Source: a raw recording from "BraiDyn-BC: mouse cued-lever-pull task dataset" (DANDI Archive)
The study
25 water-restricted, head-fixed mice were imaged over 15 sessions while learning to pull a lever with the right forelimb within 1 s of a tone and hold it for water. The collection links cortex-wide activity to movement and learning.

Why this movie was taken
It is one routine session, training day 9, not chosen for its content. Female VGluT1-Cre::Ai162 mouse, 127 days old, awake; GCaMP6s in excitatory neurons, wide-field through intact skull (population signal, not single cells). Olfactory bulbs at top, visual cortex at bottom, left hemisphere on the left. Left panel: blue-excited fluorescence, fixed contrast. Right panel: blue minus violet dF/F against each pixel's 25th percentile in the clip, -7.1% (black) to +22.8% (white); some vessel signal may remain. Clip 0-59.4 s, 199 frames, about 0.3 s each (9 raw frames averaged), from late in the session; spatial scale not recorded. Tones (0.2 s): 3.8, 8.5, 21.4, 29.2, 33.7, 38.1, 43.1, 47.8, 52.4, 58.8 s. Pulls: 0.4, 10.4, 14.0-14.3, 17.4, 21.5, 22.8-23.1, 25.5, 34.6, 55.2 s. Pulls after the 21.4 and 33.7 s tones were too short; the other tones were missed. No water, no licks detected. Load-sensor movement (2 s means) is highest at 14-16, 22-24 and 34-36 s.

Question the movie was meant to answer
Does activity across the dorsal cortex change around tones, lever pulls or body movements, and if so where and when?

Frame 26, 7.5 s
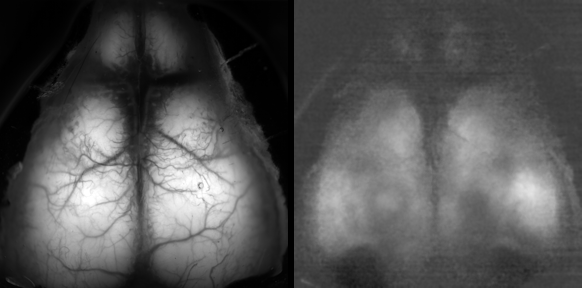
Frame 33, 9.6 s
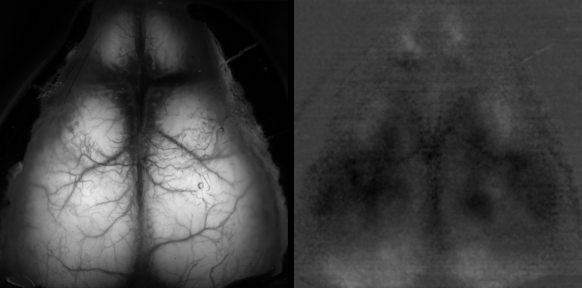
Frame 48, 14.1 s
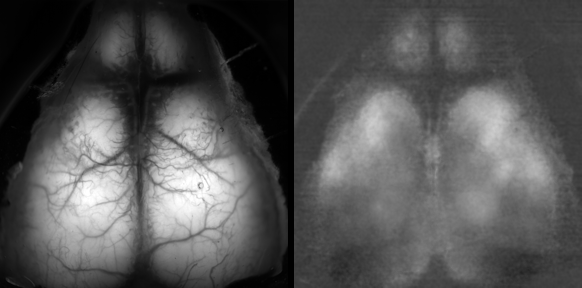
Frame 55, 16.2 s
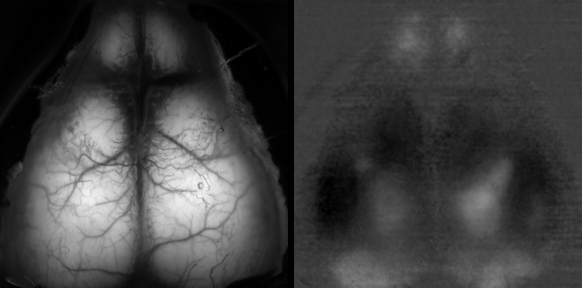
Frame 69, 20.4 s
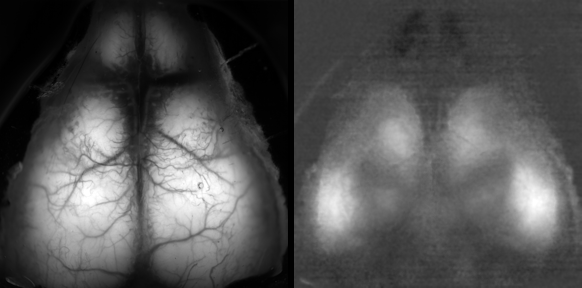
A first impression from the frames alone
Tones look predictable from the mouse's own behaviour, and frontal-lateral bursts may anticipate them. From the listed times: when a pull is the last event, the next tone comes 3.4-4.0 s later (0.4 to 3.8, 17.4 to 21.4, 25.5 to 29.2, 34.6 to 38.1, 55.2 to 58.8 s). After a missed tone with no pull it comes 4.4-5.0 s later (for example 3.8 to 8.5, 29.2 to 33.7, 38.1 to 43.1, 43.1 to 47.8, 47.8 to 52.4 s). The inference is that a pull restarts the waiting time, so tones are roughly predictable. From the notes and frames: frontal motor and far lateral cortex is active in the second or so before most tones (about 3.0-3.6, 7.8-8.4, 20.4, 27.9-29.1, 33.0, 42.0-42.9, 47.1-47.7, 51.3-52.2 and 58.2 s), often with parietal body cortex low; before 38.1 s it is weak. This could be anticipation, waiting or withholding, or whisking that returns during stillness after a pull. It also means time since the last pull confounds tone-aligned averages, and that shifting tones freely along the clip is not a strict null. The bursts are frequent, so their base rate must be tested.

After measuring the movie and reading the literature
Tone timing is the task rule; anticipation unproven
The tones depend on the mouse's own lever pulls because the published task says so; in this one-minute clip two linked cortical regions are more active than average before tones, but about half of that follows from the rule itself and it did not repeat in the same mouse three days later, so it is not good evidence that the mouse expects the tone.

The tests that would settle anticipation (session-wide hazard fit, trend across training, whisker video) could not be run. Those that could be run do not support it beyond this one clip.

Tone timing. In the main clip a tone follows the last pull by 3.4-4.0 s (5 of 5 waits) or a missed tone by 4.5-5.0 s (5 of 5). The source Methods state the rule: a random 3-4 s interval, extended by another 3-4 s if the mouse pulls. The reader inferred it correctly, and the warning that time since the last pull confounds tone-aligned averages is sound. Across six clips 17 of 22 such waits fall in 3.3-4.0 s; two of the five exceptions follow rewarded pulls, and three, in one mouse, are unexplained.

Cortex. The frontal and lateral patches of both hemispheres behave as one network (r = 0.96), separate from parietal cortex (r = 0.15). Their position suggests whisker motor and lateral somatosensory cortex, an inference because no atlas was aligned. In the 1.2 s before tones the network averages 10.9% dF/F against 5.8% overall (shift p = 0.005). Bursts precede 9 of 10 tones, but 57% of random windows contain one. Simulated tone trains that obey the rule reproduce about half of the excess (z 0.37 of 0.76); the rest is p = 0.018. The result holds in the raw panel and for other region sizes, and there is no drift or saturation problem.

It does not repeat: activity is above average before tones in 0 of 4 other testable movies. The same mouse three days later (9 tones) is below the rule-aware null; another mouse (7 tones) is quiet before tones. One mouse (4 tones) exceeds that null, but its waits do not follow the simulated rule.

Within the clip, time since the last event and time to the next tone correlate at -0.84 and fit equally well. The network is low soon after pulls and misses and climbs over 2-4 s. Recovery after misses lags that after pulls by 0.2 s, but the range (-0.4 to 1.6 s) includes both simple recovery and a countdown. Eight of ten tones were missed.

The most plausible account is an ongoing facial or whisker state that tones and pulls interrupt, with the rule placing tones where it has recovered. Cause and whisking are untested, and chance in a short excerpt remains a real rival.

The fall after tones exceeds the rule-aware null in the main clip (p = 0.012) but not on day 12 (p = 0.51), and for missed tones alone it is not significant (p = 0.09). The nearest neural result I opened is PMC8186564, where expectation was manipulated and movement controlled.

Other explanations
Chance alignment of frequent bursts in one excerpt: about 25%. For: 10 of the session's 218 tones, 57% base rate, hypothesis drawn from the same clip, absent in the same mouse on day 12. Against: p = 0.018 against the rule-aware null, 0.005 by shift, both halves.

Anticipation of the tone: about 12%. For: FL rises in the last 1.8 s (5.2, 9.0, 11.1%) and exceeds both nulls in the main clip. Against: not above average in 0 of 4 other movies was any such rise found, 8 of 10 tones were then missed, and time since last event and time to tone are nearly one variable (r = -0.84; with FL 0.53 and -0.54 in the main clip; 0.23 and -0.11 on day 12).

Withholding or waiting to pull: about 5%. FL is low just before uncued pulls in the main clip (n = 6), and only 2 main-clip waits of 3 s or more ended in a pull.

Imaging artefact: about 3%. Residual blood-flow or skull signal cannot be fully excluded, but the raw panel gives the same result.

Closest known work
Nearest for the timing: PMC12307678 (source; opened): states the rule; nothing about timing is left as new.

Nearest for the neural idea: PMC8186564 (Orsolic 2021; opened): mouse wide-field imaging with hazard-rate blocks; temporal expectation modulates motor-cortex responses to visual evidence. Same idea, but expectation was manipulated and movement controlled; not a pre-tone rise. What would be left as new is a rise in frontal-lateral cortex before a self-timed tone, which is not demonstrated here.

PMC7142160 (Gilad & Helmchen 2020; opened): barrel cortex rises before expected texture touch after an auditory start cue, earlier in experts and before movement onset. Similar area, but cued and tied to touch.

PMC8285666 (Esmaeili 2021; opened): transient reduction of orofacial cortex after a whisker stimulus in trained mice. Resembles the post-tone fall; different stimulus and area.

PMC10860602 (abstract only): inter-areal inputs to barrel cortex during whisking; background for the whisking reading.

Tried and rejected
Burst count: 9/10, but 57% base rate. Frontal-lateral minus parietal: high before tones in two other mice (p = 0.005 each), but FL itself is not above average there; parietal is low, so not a repeat. Still periods: away from tones 4.0% against 10.9% pre-tone in the main clip, but on day 12 7.3% against 5.9%, the opposite order. Waits without a tone: too few, as the rule ends most of them with one. Lag test: too imprecise. Missed-tone fall: not significant. 

Could processing have produced it? The baseline (one constant per pixel) cannot create tone-locked timing. Pre-tone frames all end before the tone, and the rise fills the last 0.9 s, so 0.3 s averaging cannot leak it backwards. The raw left panel gives the same excess (z = 0.80 against null 0.45, p = 0.010), so violet subtraction did not make it. Choosing a 60 s excerpt of a 30 min session could have, and cannot be tested here.

Not run: session-wide hazard fit, learning trend across 15 days, face video (data not available). A check failed on a missing import.

